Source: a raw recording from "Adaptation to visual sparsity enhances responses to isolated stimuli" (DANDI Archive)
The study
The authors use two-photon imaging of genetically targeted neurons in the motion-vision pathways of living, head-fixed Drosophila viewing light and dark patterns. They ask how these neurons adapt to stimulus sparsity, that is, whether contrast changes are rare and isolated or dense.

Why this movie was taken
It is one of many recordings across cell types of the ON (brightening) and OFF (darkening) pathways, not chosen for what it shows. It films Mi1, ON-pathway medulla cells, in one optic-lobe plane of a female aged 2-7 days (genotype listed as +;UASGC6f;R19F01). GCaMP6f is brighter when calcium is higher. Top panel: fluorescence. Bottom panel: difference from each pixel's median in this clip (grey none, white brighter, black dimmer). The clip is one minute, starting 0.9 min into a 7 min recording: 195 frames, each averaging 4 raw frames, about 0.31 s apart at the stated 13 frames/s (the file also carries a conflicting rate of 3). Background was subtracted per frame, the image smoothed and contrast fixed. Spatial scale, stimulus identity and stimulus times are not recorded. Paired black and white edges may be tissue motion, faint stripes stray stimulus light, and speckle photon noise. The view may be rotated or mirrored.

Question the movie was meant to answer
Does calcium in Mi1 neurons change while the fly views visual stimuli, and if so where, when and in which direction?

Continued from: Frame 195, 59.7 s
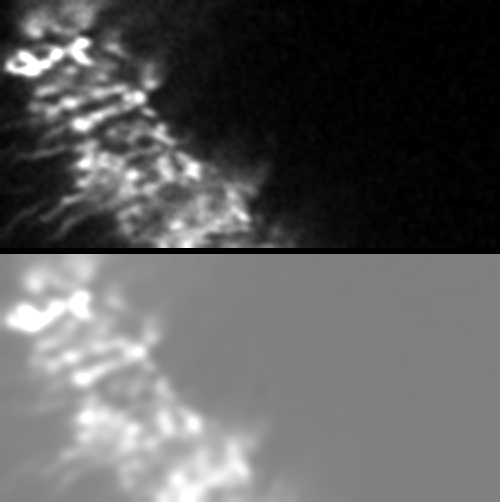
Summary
Each Mi1 serves one medulla column and, from other work, depolarises when brightening reduces L1's glutamatergic inhibition, with GABAergic inhibition also contributing [PMC6845231], then excites T4. The neurons were near rest at 0.0 s. From about 2.5 s to 46 s, calcium swept along the band of columns eight times, 5.8-6.6 s apart, strictly alternating direction; in the eighth the lower columns led at 44.9 s. Most columns recovered within about a second. This fits a bright edge or bar crossing neighbouring receptive fields. In other work Mi1 holds a calcium plateau while light stays on [PMC13211874], so full recovery favours a bar or brief brightening over an edge that leaves lasting light. Between sweeps, single columns or small groups responded, as the ring-shaped unit did at 13.8 and 14.8 s, just before a sweep. Knots across the band rose with the strands linking them, probably as arbors of the same cell, and inner-flank axons often joined in.

From 50.5 s the pattern changed. Separate groups of columns responded repeatedly, and calcium stayed above median along most of the band until 59.7 s. Denser contrast changes probably left too little time for clearance.

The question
Yes, Mi1 calcium changes, mainly upward, in the columnar arbors and flank axons. The unlabelled region beyond the band stays flat. The 0.0 s frame shows near-rest, 14.8 s a local response, 27.7 s the lower-band remainder of a downward sweep, 45.5 s an upward sweep reaching the upper band, and 59.7 s widespread activity. Arbors keep their outlines while brightening, so motion cannot explain the large rises. Dips below median are small and mostly match each column's resting level, so no decrease is secure.

The movie answers where, when and in which direction clearly, but the visual link only partly. Regular, alternating sweeps strongly suggest stimulus locking, and another fly's Mi1 recording of the same length shows similar alternating sweeps about 6 s apart; its last, downward sweep falls at nearly the same recording time as the first one here. Stimulus identity and times are still missing, so adaptation to sparsity cannot be judged.

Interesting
1. Calcium stays raised after about 50.5 s. It could reflect summed responses to dense input, incomplete extrusion, or raised excitability with behaviour. Fairly sure it is calcium, because known arbors keep their layout and a static bright speck beside the band changes little; unsure of cause. Test with known sparse and dense stimuli, voltage imaging and recorded walking, and by silencing C2, whose feedback limits Mi1 responses [PMC13211874].

2. The ring-shaped unit often responds alone early and joins the first seconds of the late activity, yet stays near its median from about 54.5 to 58.2 s before doubling at 58.8 and 59.7 s. Its receptive field may receive little brightening then, its gain may have fallen, or its median may be raised. Fairly sure of the difference, unsure why. Map its receptive field, then repeat identical flashes before and after dense stimulation.

3. In the late activity the parallel fibres brighten about every 1.5 s, while other columns show no clear rhythm. A periodic stimulus may cross their receptive fields, or chance may order dense flicker this way over only about six cycles. Low to moderate confidence. Test by aligning responses to the recorded stimulus and repeating the same sequence.

